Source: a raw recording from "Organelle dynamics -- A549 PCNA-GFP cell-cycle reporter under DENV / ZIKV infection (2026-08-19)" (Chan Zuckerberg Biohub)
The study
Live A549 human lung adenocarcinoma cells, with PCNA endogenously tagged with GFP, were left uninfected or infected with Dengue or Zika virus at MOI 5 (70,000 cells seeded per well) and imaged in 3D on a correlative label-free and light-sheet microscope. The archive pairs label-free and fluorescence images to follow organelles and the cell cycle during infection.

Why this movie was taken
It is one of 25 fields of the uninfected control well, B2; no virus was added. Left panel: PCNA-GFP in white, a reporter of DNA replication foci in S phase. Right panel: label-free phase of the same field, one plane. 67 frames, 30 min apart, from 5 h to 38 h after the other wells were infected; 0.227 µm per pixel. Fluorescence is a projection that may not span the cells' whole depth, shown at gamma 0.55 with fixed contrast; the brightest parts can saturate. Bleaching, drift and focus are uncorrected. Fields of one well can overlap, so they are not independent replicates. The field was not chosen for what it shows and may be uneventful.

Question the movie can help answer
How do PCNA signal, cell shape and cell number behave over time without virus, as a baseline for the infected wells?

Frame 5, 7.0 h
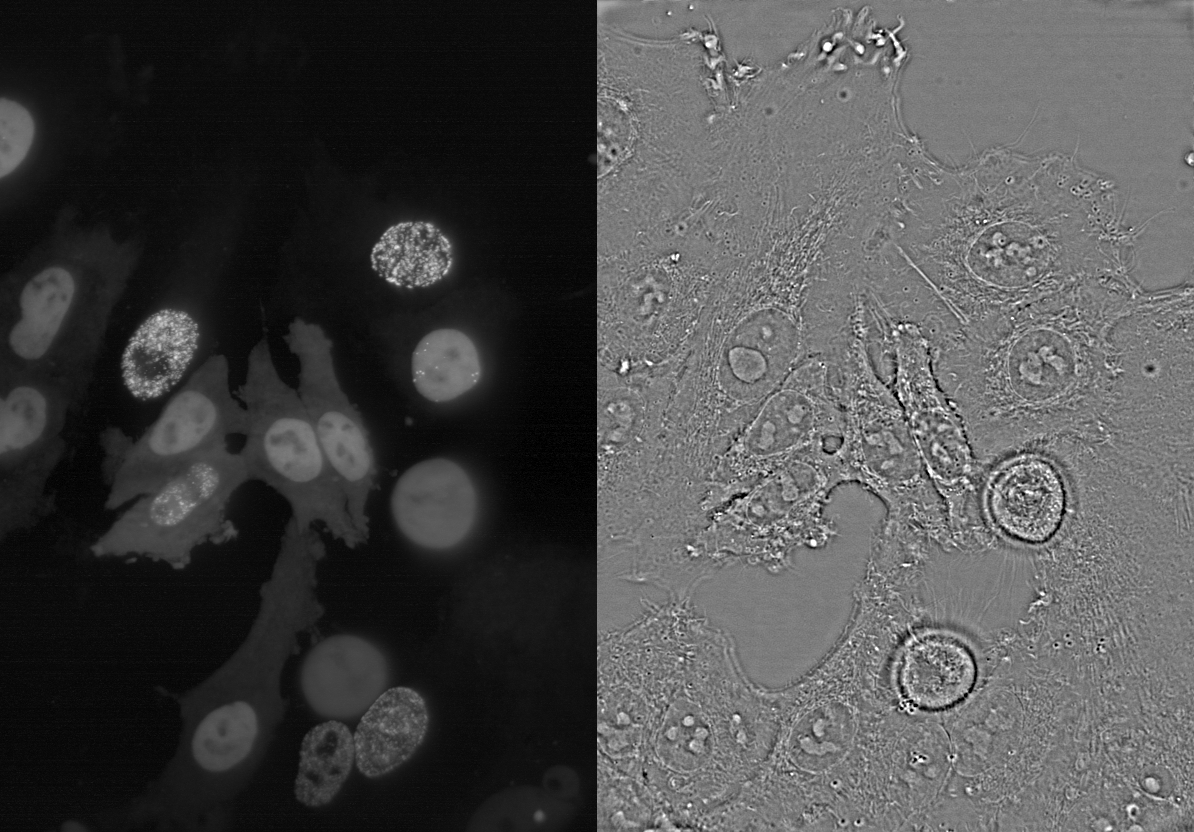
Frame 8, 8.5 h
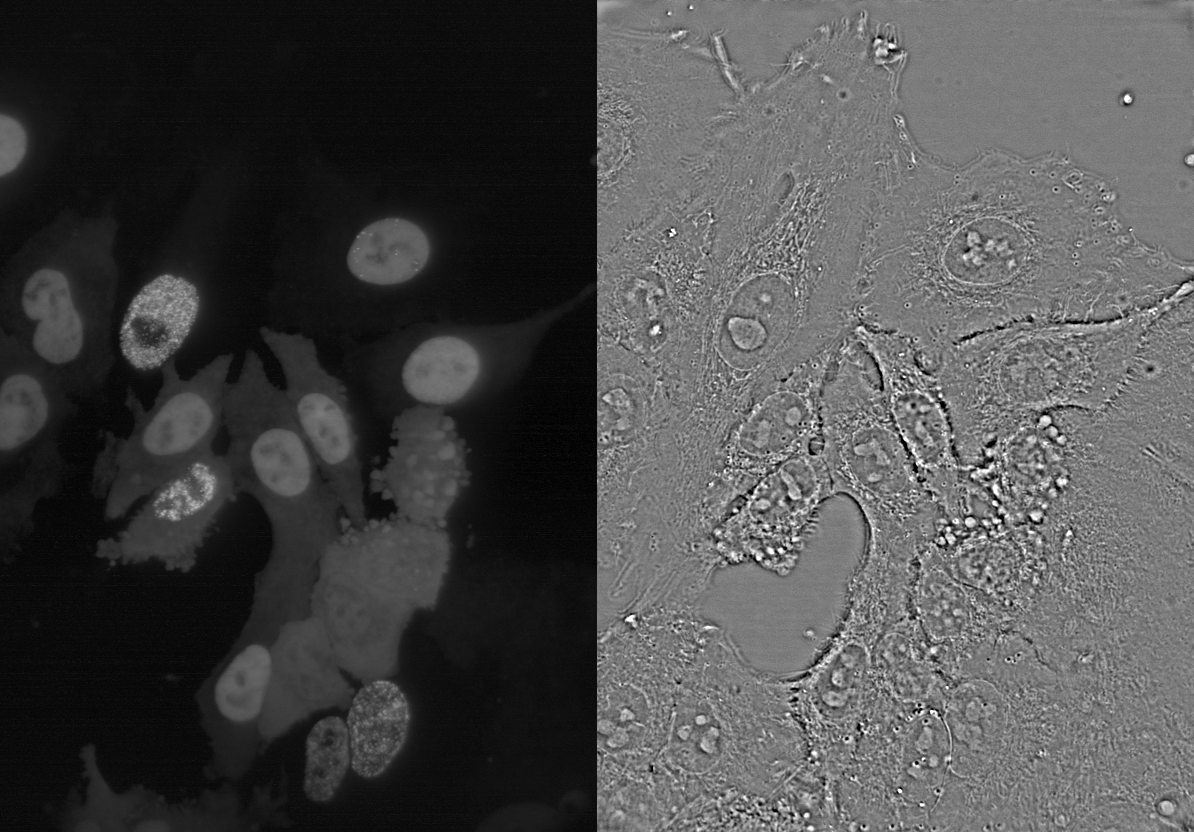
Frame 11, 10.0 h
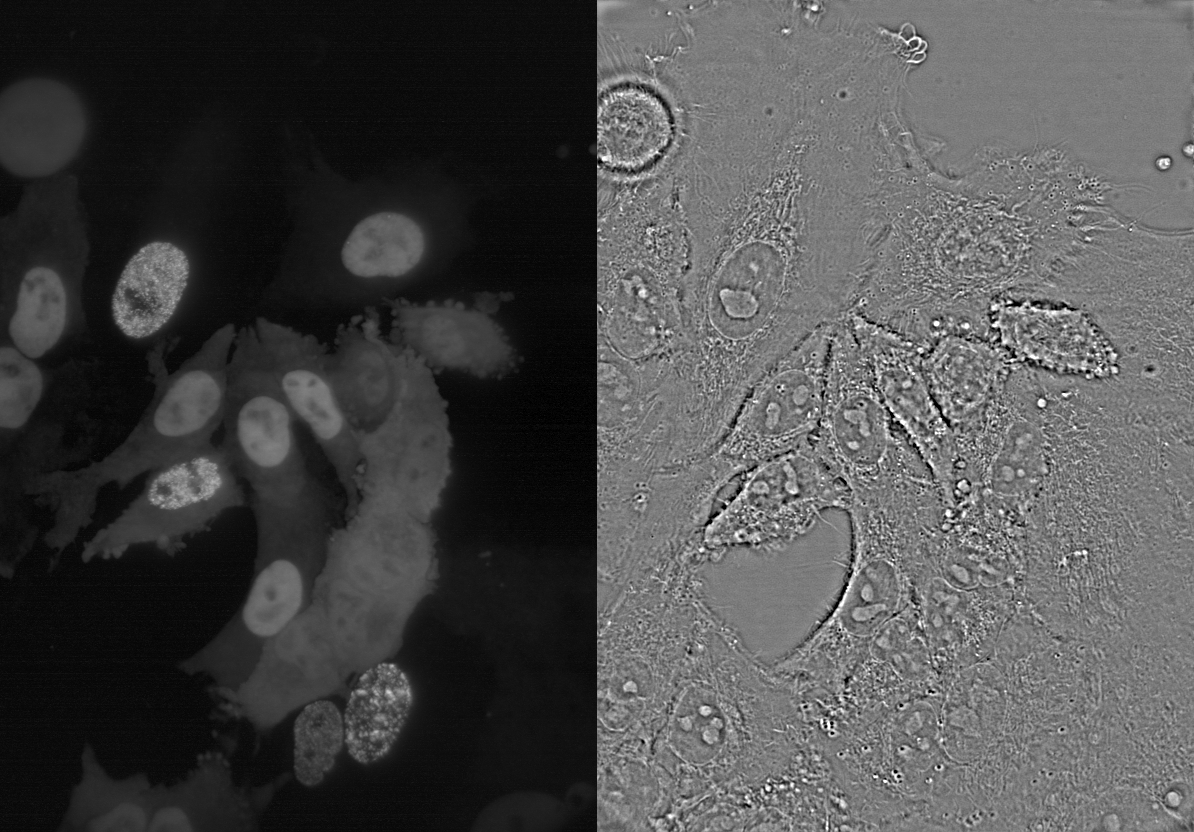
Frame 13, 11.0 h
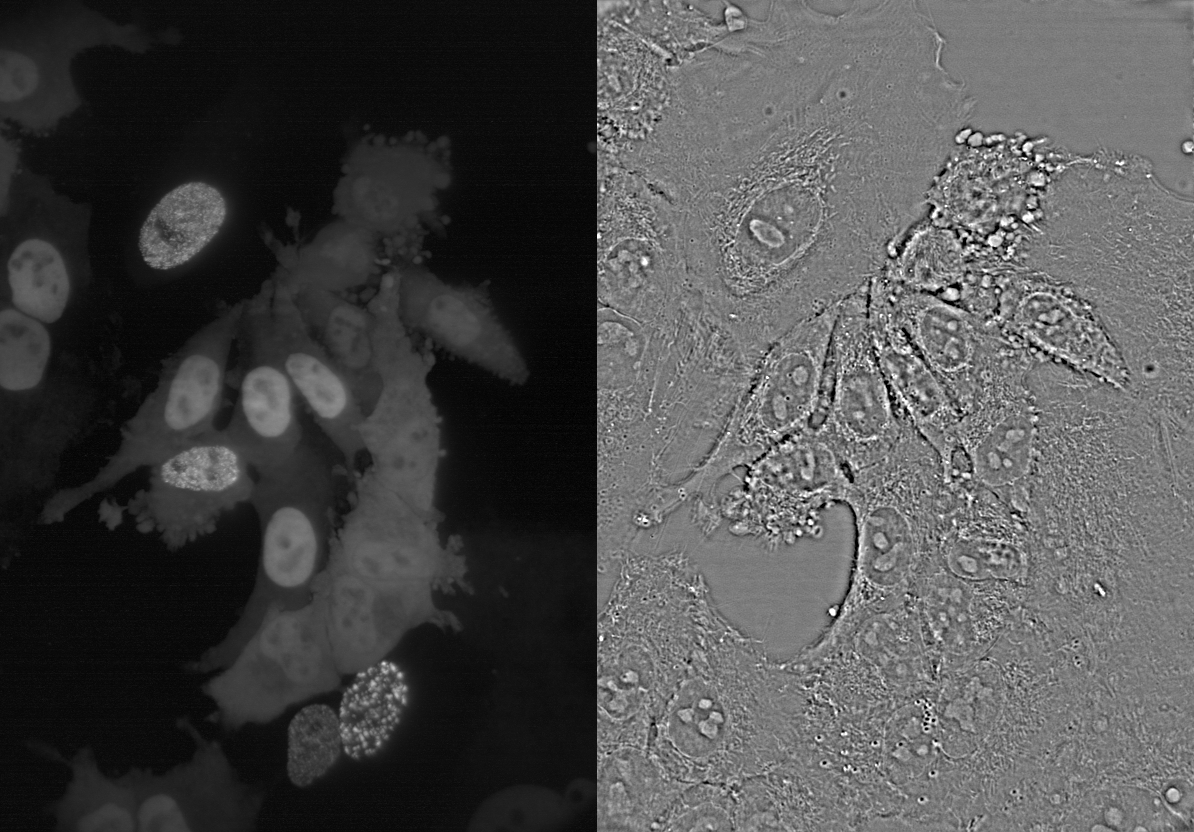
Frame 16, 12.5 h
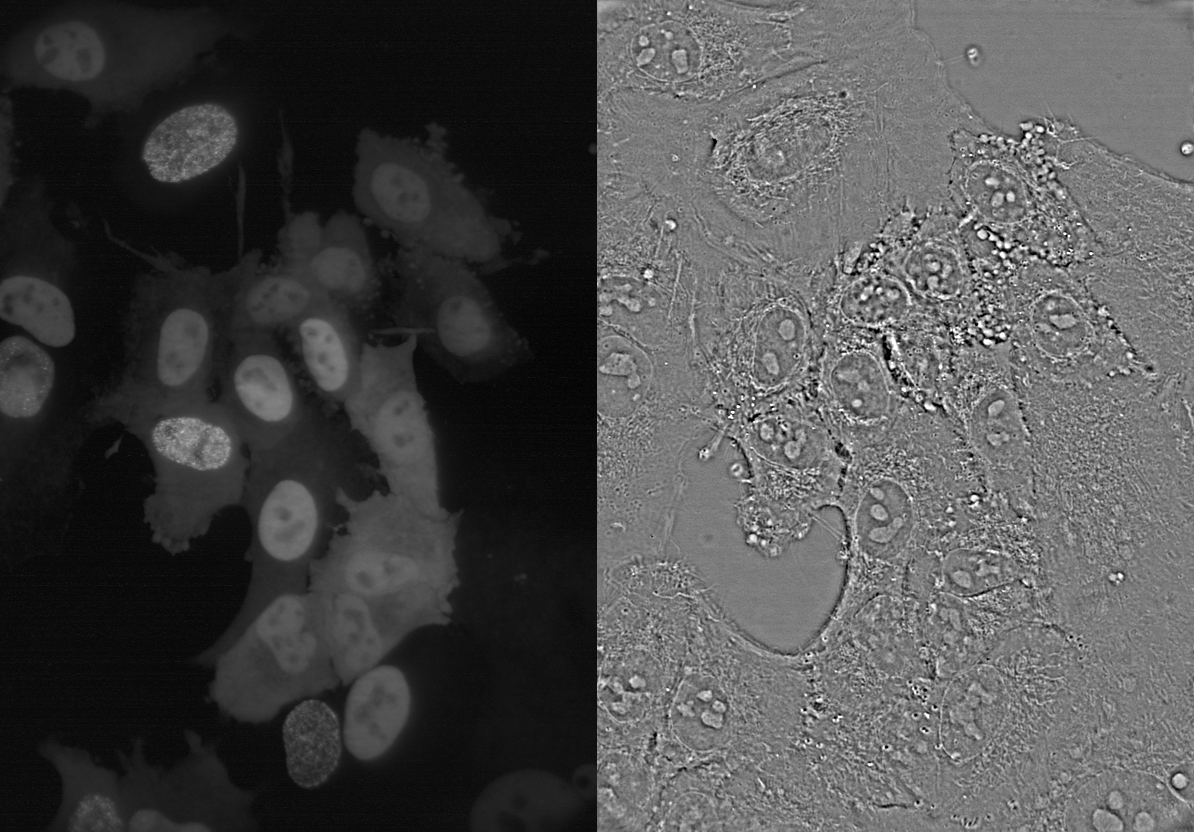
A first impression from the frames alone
Long G2 phases appear only among cells that left S phase in the second half of the movie. By my timings, all five cells that left S before 20 h divided within about 0.5-3 h. Later exits split into two groups. Four divided after about 1-4 h (exits near 27.5, 27.5, 29.5 and 35 h). The other four stayed flat and undivided for far longer: the large upper cell about 16.5 h, the gap-side cell at least 11.5 h, the upper-side nucleus at least 7.5 h and the central nucleus at least 6 h. Known biology: G2 checkpoints hold cells with unreplicated or damaged DNA. Inference: the change with time could reflect accumulated light dose, crowding or ageing medium, and would matter when infected wells are compared late in infection. Few cells were followed, and exits after 35 h are cut off by the end of the movie.

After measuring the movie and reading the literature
Long waits before division are not only late
In five fields of uninfected lung cancer cells, 4 of 18 cells that finished copying their DNA early in filming, and 9 of 21 that finished later, waited six hours or more before dividing, so long waits are not confined to the late part, though a mild lengthening with time remains possible.

After copying their DNA, cells pass through G2 before dividing. PCNA-GFP shows both ends: late-S foci vanish within about one frame, and at mitosis the nuclear signal spills into the cell. The reader claimed that long G2 appears only among cells leaving S phase late in the film, perhaps from light dose, crowding or old medium.

What cannot be tested comes first. No low-light, sparse or fresh-medium movie and no damage marker exists, so the cause is open. All five fields are one well, overlap is not excluded, and one observer timed mitosis.

In this field the pattern is there. Four early exits divided after 2-2.5 h. Later, four cells divided after 1.5-3.5 h, while four others waited 16.5, at least 11.5, at least 7.5 and at least 6 h. With 0 of 4 against 4 of 8, chance is not excluded (p = 0.21). The large upper cell is not permanently held: its envelope breaks down in the last frame.

The word 'only' fails in neighbouring fields for waits of six hours or more. Cells leaving S at 9.5, 10.5, 13 and 18 h waited 8.5, 7, 7.5 and 7.5 h. That is 4 of 14 early against 5 of 13 late exits there, and 4 of 18 against 9 of 21 in all fields (p = 0.69 and 0.31).

Several results go the other way. Using all 46 exits with censoring, the chance of entering mitosis falls with later exit (hazard ratio 0.63 per 10 h, p = 0.02; 0.57, p = 0.015 within fields), and the direction survives leaving out any field. Without the field that suggested the idea, p = 0.08. Waits of nine hours or more occurred in 0 of 18 early and 4 of 18 late exits (p = 0.10). So a modest lengthening is plausible, about 60%, but not established.

The simplest account is ordinary variability, as PCNA-reporter work in other lines describes: G2 is strongly variable with a long tail. A549 can also pause in G2 after drugs. Fast and slow cells sat side by side at the same hours, and S length did not change with onset time, which does not suggest a general brake.

A lead that leftover PCNA dots mark slow cells did not hold firmly: it appears at middle thresholds (rho 0.50, p = 0.006) but not at the lowest (p = 0.14), with clear counterexamples.

The projection could hide a few last foci and shift an exit by a frame or so; it cannot create waits of 7 h. For comparing infected wells, untreated G2 in these fields already ranges from 1.5 h to over 16 h.

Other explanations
1) Light dose, crowding or ageing medium slowing G2 with time. FOR: pooled trend and >=9 h tail. AGAINST: p = 0.08 without the discovery field; 4 of 18 early exits already long; S length flat. The three cannot be separated and none was measured. About 40% as a contributor.
2) Residual replication or repair sites in individual cells. FOR: dots 1-1.5 h after S exit, 41 nuclei: rho with G2 0.50 (p = 0.006), area-adjusted hazard 0.45 (p = 0.019) at one threshold; unrelated to exit time (rho 0.05). AGAINST: not robust. At the lowest threshold no effect (rho 0.28, p = 0.14; hazard 1.47, p = 0.47), at the highest hazard p = 0.18; counterexamples: 5 dots with G2 3 h, 0.5 dots with 7.5 h. No damage marker. About 25%.
3) Large or polyploid nuclei. FOR: area vs G2 among dividers rho 0.55, p = 0.002. AGAINST: no effect once censored cells are kept (p = 0.74). About 15%.
4) Long S predicts long G2: hazard 0.70 per h, p = 0.09, 19 cells, inconclusive.
5) Display, focus, projection or censoring artefact. The index falls within about one frame, mean grey rises rather than bleaches. Early exits have more follow-up, so censoring cannot hide early long G2. A shallow projection could shift S exit by a frame or so but not by 5 h. <5%.

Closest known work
Nearest: PMC6423720 (opened): PCNA-mCherry phase durations in RPE, U2OS and H9; G2 highly variable, right-skewed, uncoupled from S, lengthened by damage. Same logic; other cells, and no G2-against-time-in-movie analysis in the passages read. Left as new here: only the tally for untreated A549 against time of S exit in one well.
PMC5464964 (opened): endogenous PCNA used to call S/G2 and G2/M as here.
PMC11876327 (opened): A549 with endogenous mRuby-PCNA; prolonged p21-dependent G2 arrest after chemotherapy. Same line, drug-treated.
PMC9226383 (opened): replication stress leaves DNA synthesis in G2 and delays mitosis; EdU and drug.
PMC12738901 (opened): dose-dependent light delay of division in CHO, weaker at 475 nm.
PMC8718804 (opened): blue light in PC3; mitotic delay an insensitive readout.
Passages, not whole papers, were read; the search was not exhaustive.

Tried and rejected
First segmentation broke late-S nuclei and tracks; replaced. Template matching for field overlap was discarded: adjacent frames of one field scored only 0.07-0.12. The dots-predict-G2 lead was demoted after the threshold check. Nuclear area: not significant with censoring. S length against G2: p = 0.09; S length against time: none. Three tracks (topR in 0134, far-right in main, giant in 0078) were timed by eye; six extra edge sequences were checked by eye. Cells whose S exit was not seen were left out. Not run: infected wells, which confound time with infection; the other 20 control fields, not available; blinded second scoring.

